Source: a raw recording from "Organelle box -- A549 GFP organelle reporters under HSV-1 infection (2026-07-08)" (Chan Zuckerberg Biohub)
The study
Live A549 human lung adenocarcinoma cells, each well carrying one GFP-tagged organelle marker, were left uninfected or infected with mCherry-tagged herpes simplex virus 1 (HSV-1) at MOI 3 and imaged on a spinning-disk confocal.

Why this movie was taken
It is one field of an uninfected control well (D5), for comparison with infected wells carrying the same marker; nobody chose it for what it shows. Top left: GFP-ATP1B3, a plasma membrane marker, as a maximum projection that may not span the cells' whole depth. Top right: label-free phase reconstructed from brightfield, one plane. Bottom left: the viral mCherry channel, which reports infected cells, one plane. Bottom right: Hoechst (DNA), one plane. There are only 7 frames, at 0, 3, 6, 9, 12, 15 and 18 h after virus was added to the infected wells; no virus was added here. Cells can move, divide or detach unseen between frames. Scale 0.351 µm per pixel. Fluorescence is reduced in size and shown at fixed contrast with gamma 0.7; the brightest parts can saturate. Bleaching, drift and focus are uncorrected. Fields of one well may overlap and are not independent replicates.

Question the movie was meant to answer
Without virus, what happens to the cells, their nuclei and the ATP1B3 signal over 18 h, and does anything appear in the mCherry channel?

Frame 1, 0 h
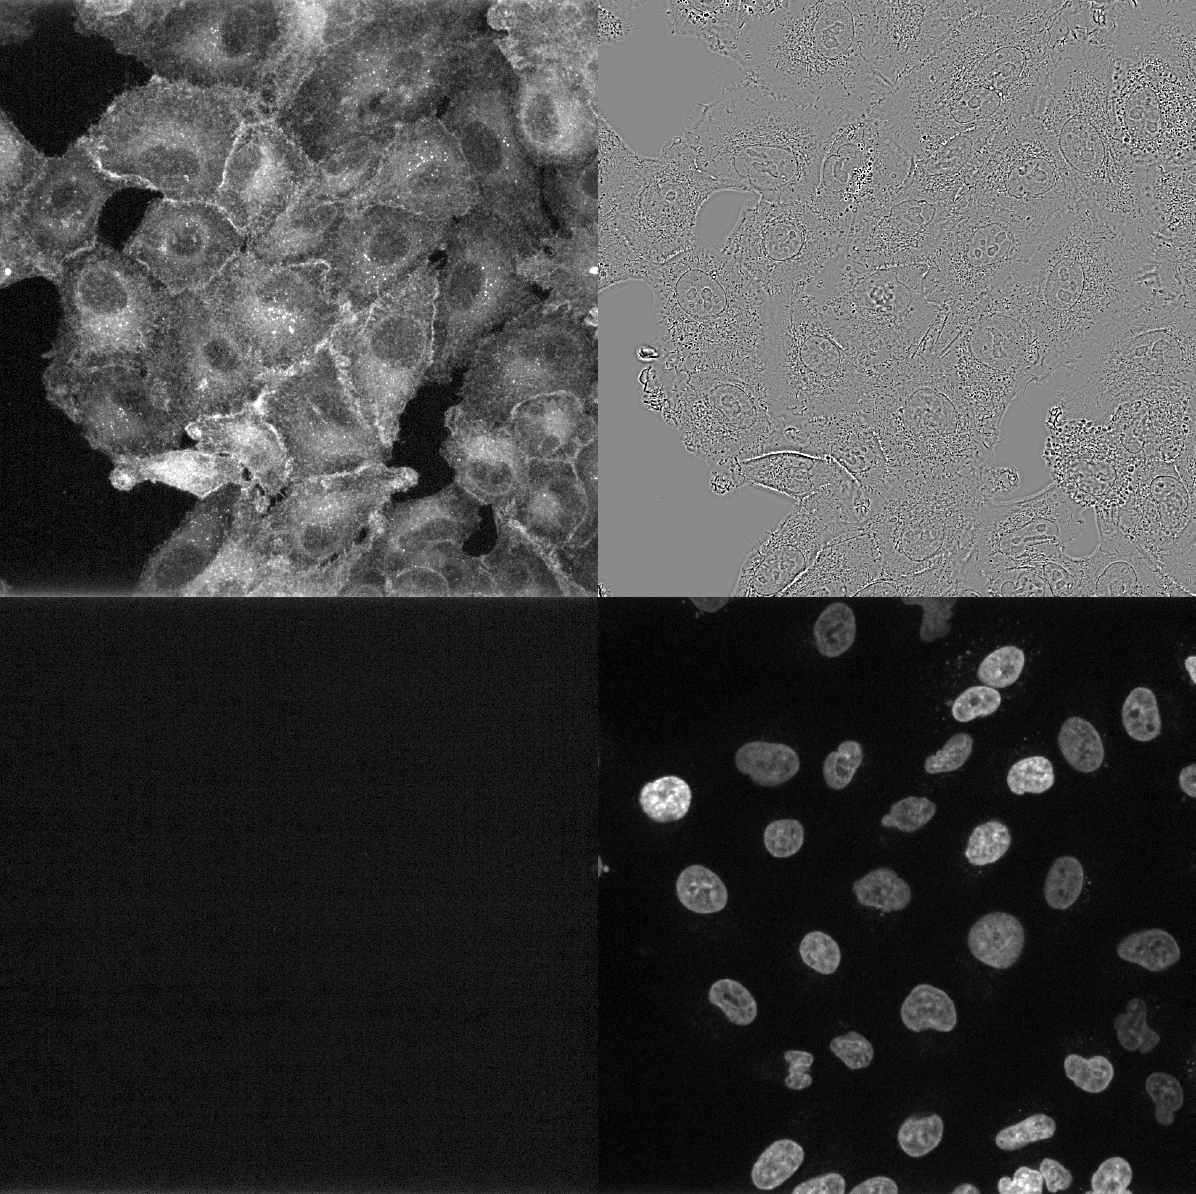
These A549 cells are lung epithelial tumour cells growing as a flat, incomplete sheet, and each carries GFP on ATP1B3, the β3 subunit of the Na⁺/K⁺-ATPase. In other work, the β subunit pairs with the catalytic α subunit in the ER, helps it fold and escorts it through the Golgi to the surface, where the pump exports Na⁺ and imports K⁺. The marker therefore reports both the cell surface and the traffic that supplies it. In infected wells HSV-1 could disturb either; this well shows what the cells do without virus.

At 0 h the sheet looks healthy. ATP1B3 lines many cell-cell contacts and ruffled free edges, where membrane is folded or seen edge-on, while a fainter haze covers the cell bodies. Bright puncta and haze beside the nuclei are probably Golgi and endosomal pools. One narrow cell at a free margin is much brighter, perhaps because it is contracted and thicker or expresses more GFP.

Nearly all nuclei are in interphase, with nucleoli visible; several are lobed, which is common in tumour lines. One brighter, coarsely textured nucleus near the left gap could be approaching mitosis, but a single frame cannot say. The mCherry channel holds only background, as expected without virus.

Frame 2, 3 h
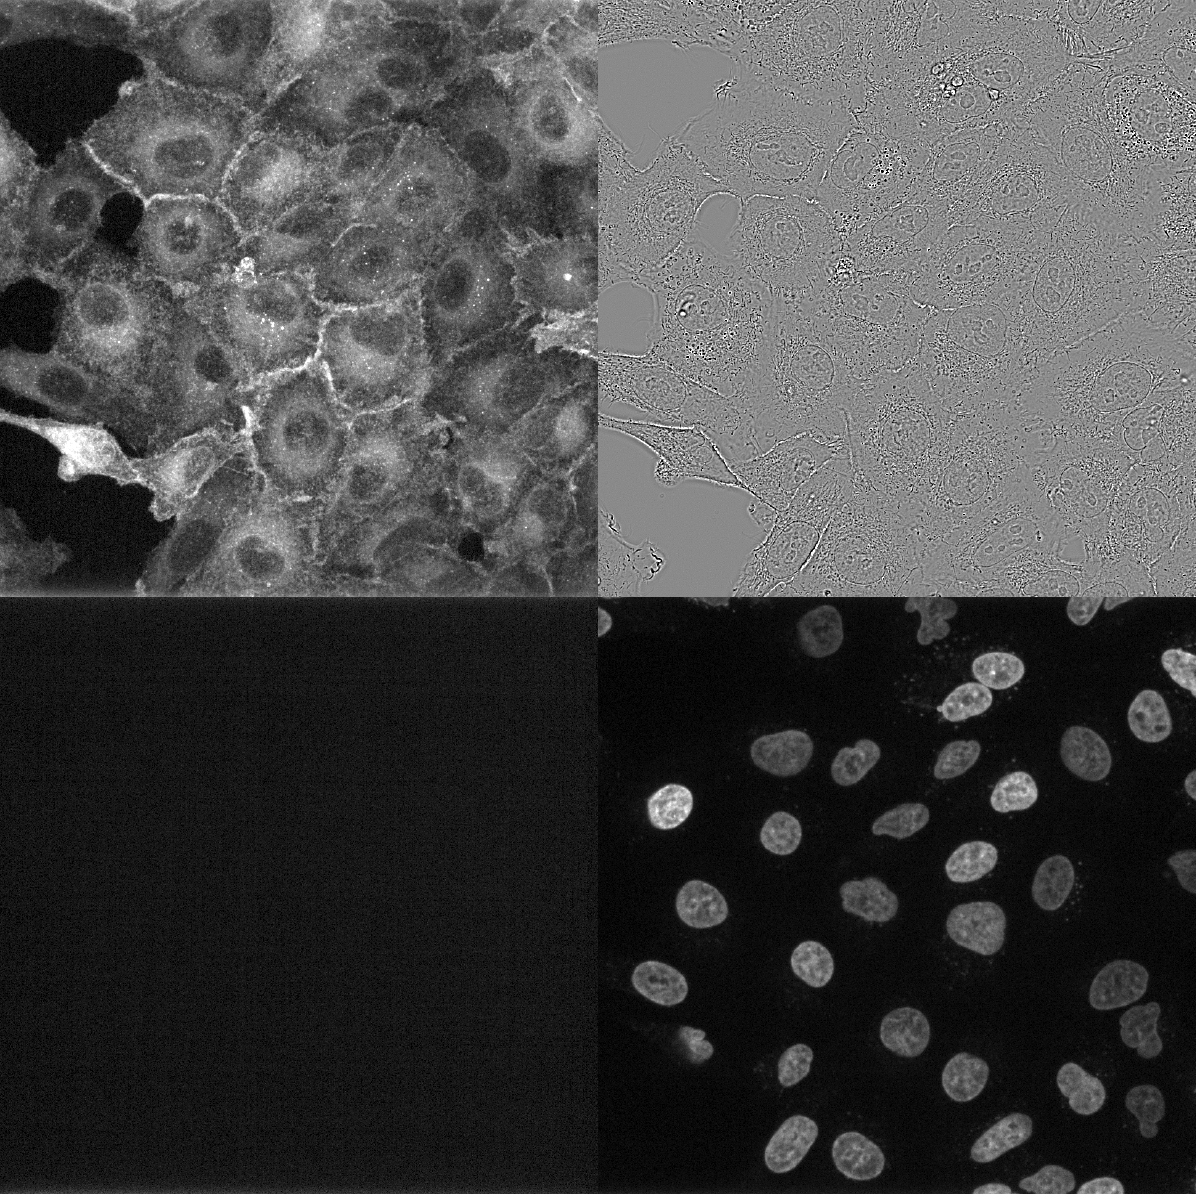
The uninfected sheet is migrating and closing its gaps. Cells on either side of the lower-right gap have met, leaving only a pinhole by 3 h. At the left margin, one edge cell has carried its nucleus about 27 µm outward, dividing the large opening. The bright narrow cell has advanced too, by nearly 40 µm, stretching into a spindle with a long process. Rac- and Arp2/3-driven protrusion with myosin-driven rear retraction probably powers this, as in other migrating epithelial cells.

Behind the margin, ATP1B3 forms longer, more continuous lines at several contacts. Neighbouring membranes have probably pressed together and stand more upright, so each contact holds more pump-bearing membrane in projection; extra delivery or retention of the pump is also possible. Perinuclear puncta persist.

The coarse nucleus near the left gap remains single and in interphase. It is still the brightest in the sheet, so it may be in G2, but staying in interphase for 3 h does not settle whether it is nearing mitosis. No mitotic figures are visible, and mCherry remains at background.

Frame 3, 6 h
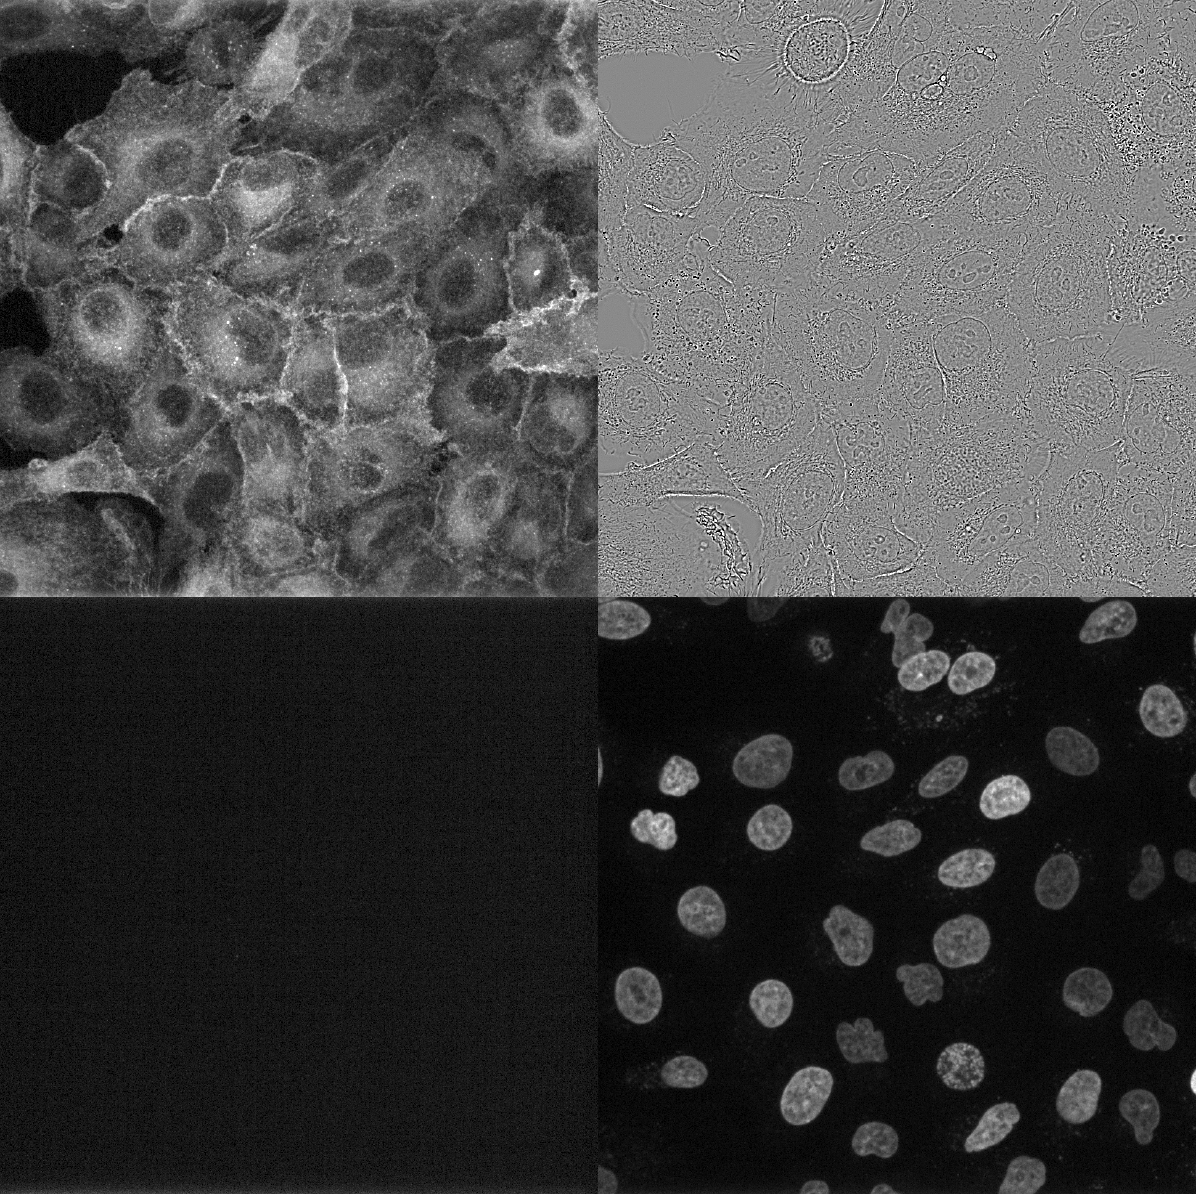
The uninfected cells are now cycling as well as migrating. Where the coarse nucleus sat near the left gap, two small, bright, crumpled nuclei lie in adjoining cells, so that cell probably divided within the interval and its daughters are in early G1. A paired set of lobed nuclei in the central sheet, where one stood before, suggests a second division.

A cell at the upper margin has rounded up on radiating retraction fibres with its chromatin in a ring, fitting prometaphase. Another, lower in the sheet, is still flat with granular, condensed chromatin, probably prophase.

A broad cell has spread into most of the lower-left opening, and the small hole above has nearly closed. ATP1B3 contacts have rearranged: some smooth lines are now serrated, while a sharp one separates a large central cell from a presumed daughter. That large cell met the mother along a bright border at 3 h, so the contact was probably handed on through the division. Perinuclear ATP1B3 persists, and mCherry remains at background.

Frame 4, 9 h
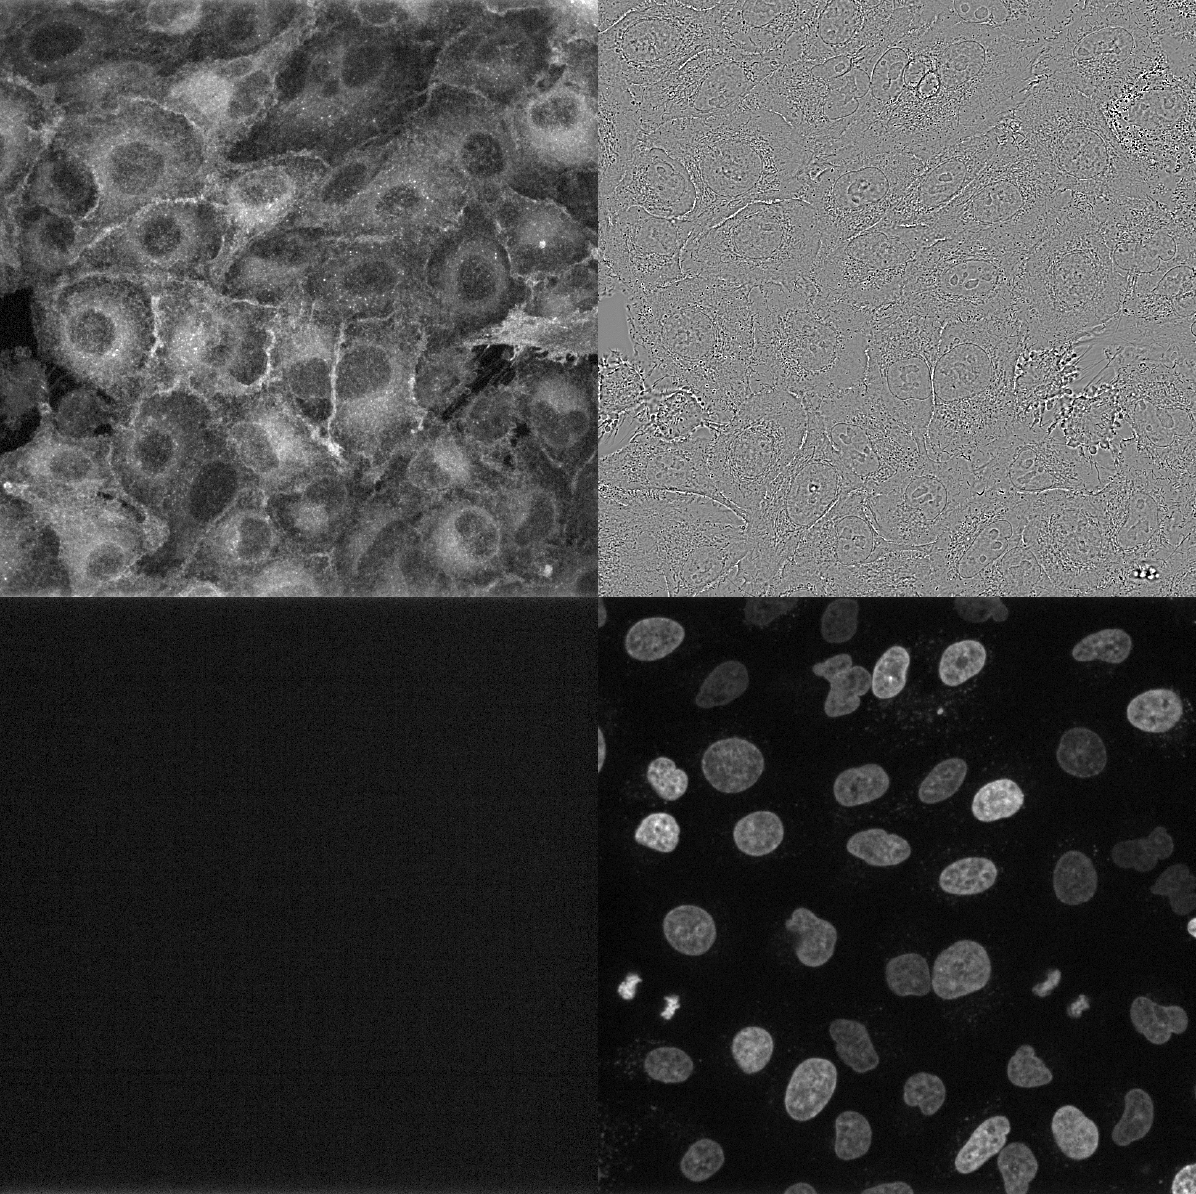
The uninfected sheet is dividing actively. Two cells that were flat and in interphase at 6 h, one beside the left gap and one in the right-hand sheet, have each segregated their chromatin into two compact, separated masses, fitting late anaphase or telophase. Entry into mitosis and chromosome separation therefore took under 3 h. The paired cell bodies are heavily blebbed, probably as actomyosin pressure pushes membrane off the cortex during cytokinesis. Fine ATP1B3-bearing retraction fibres span the ground they vacated.

Two smaller nuclei now flank the former site of the granular nucleus, supporting my prophase reading. Two dim nuclei near the upper margin are probably daughters of the ring-stage cell. Both earlier presumed daughter pairs have smoother nuclei, consistent with re-expansion in G1.

Spreading cells have closed the upper-left opening and filled the lower-left one. The sharp central ATP1B3 contact persists, so that junction outlasts nearby rearrangement. mCherry remains at background.

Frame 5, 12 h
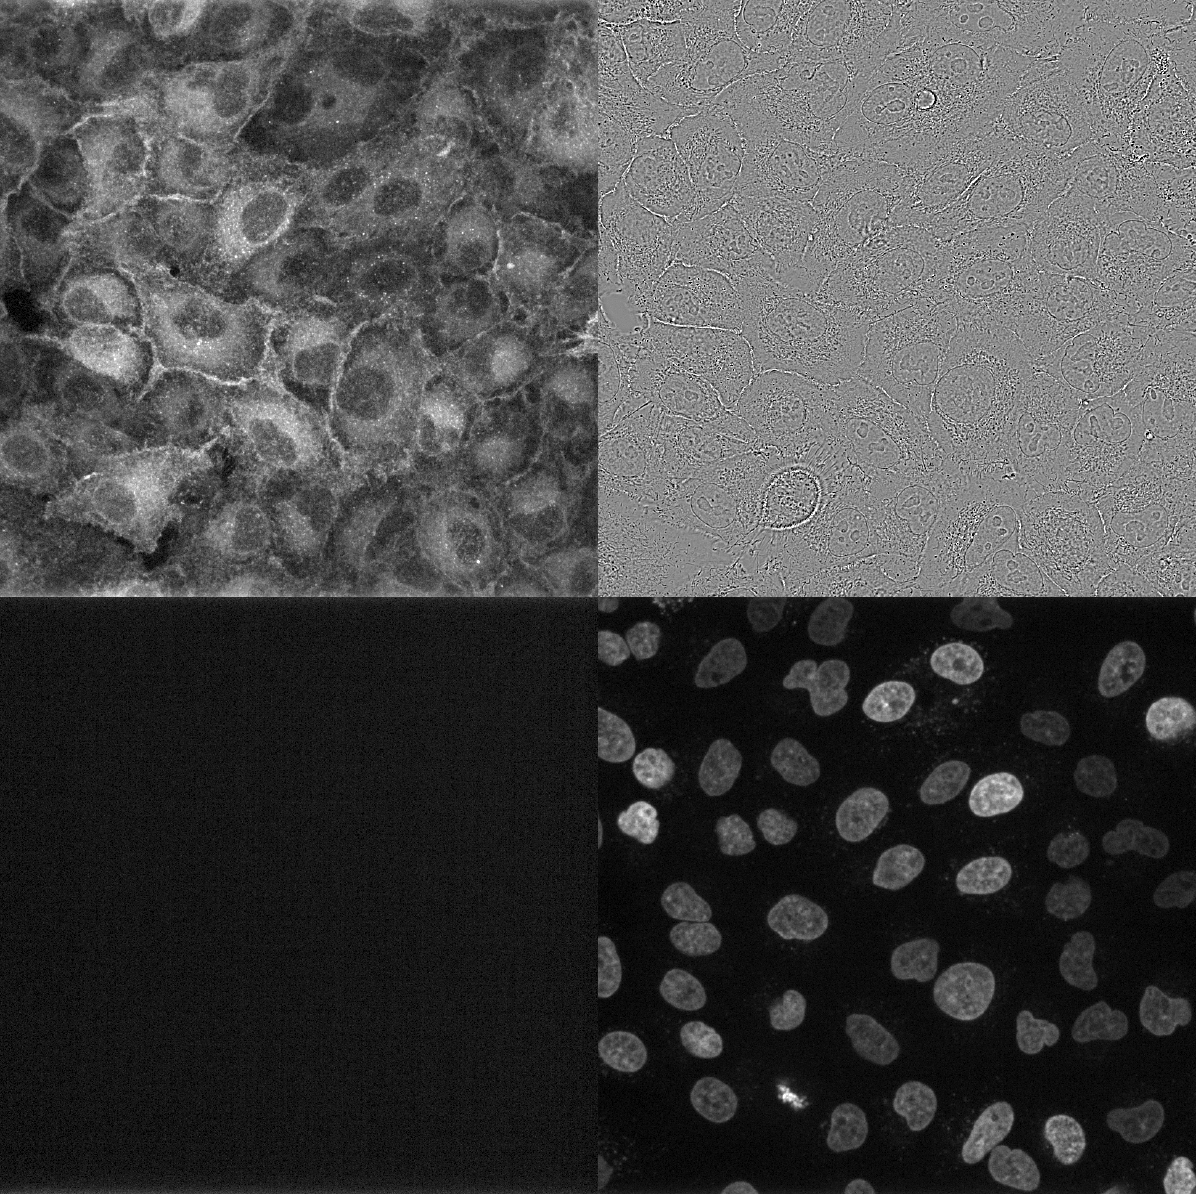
The uninfected sheet is at its busiest so far: at least five nuclei that were single at 9 h, four in the left half and one toward the right edge, are now pairs of smaller nuclei with decondensed chromatin. These cells probably went from late G2 through cytokinesis into early G1 within 3 h. In one left-side pair, a straight boundary already separates two compact, ATP1B3-rich daughters, so sisters seem to build or keep a shared contact soon after division.

Both 9 h telophase pairs have re-formed interphase nuclei, and their blebbed bodies have flattened, fitting a relaxed cortex and renewed adhesion. Respreading covers most of the ground where retraction fibres lay, and the left gap has shrunk to a small hole. More cells are entering mitosis: lower in the sheet, a large interphase nucleus has given way to compact, irregular chromatin in a rounded cell, probably prometaphase or metaphase, and near the lower right a nucleus has turned granular, probably prophase.

The sharp central ATP1B3 contact persists but now curves around the larger cell, perhaps because tension shifted as neighbours divided. mCherry remains at background.

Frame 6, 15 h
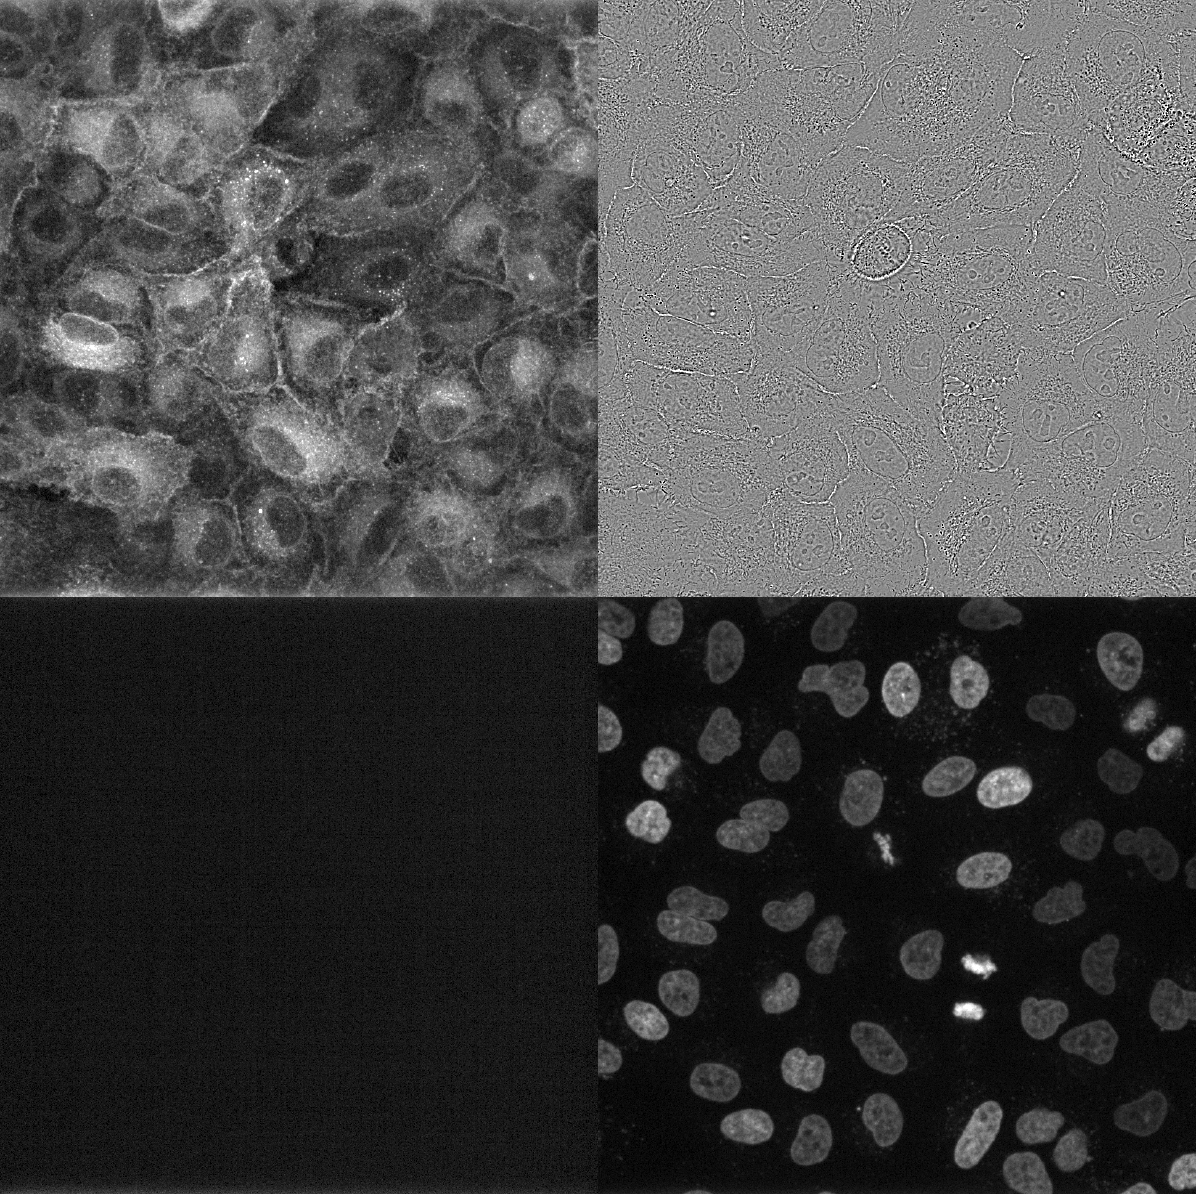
The uninfected cells are still dividing, and mitosis is now remodelling contacts. The large cell bordered by the long-lived central ATP1B3 contact has separated its chromatin into two compact masses, fitting late anaphase or telophase. That contact has become fainter and broken beside the dividing cell, though not lost. Its membrane was probably redistributed as the cell changed shape; loss of pump is not required.

Nearby, a flat interphase cell has rounded around an irregular chromatin bar, probably late prometaphase or metaphase, opening a small gap beside it. A pair of compact ATP1B3-rich bodies at the right edge hold small, bright nuclei, fitting telophase or early G1. The large ATP1B3-lined cell left of centre is now two cells. The rounded mitotic cell lower down has probably yielded two interphase nuclei, and the granular nucleus near the lower right has also been replaced by a pair, supporting prophase.

One left-side sister is now much brighter than the other, with a sharp perinuclear rim, perhaps from a thicker body or from ER-held ATP1B3; in other work, unassembled pump subunits are held in the ER (PMC8192048). Another cell has gained perinuclear puncta, probably endosomal or lysosomal. The left hole has closed; mCherry remains at background.

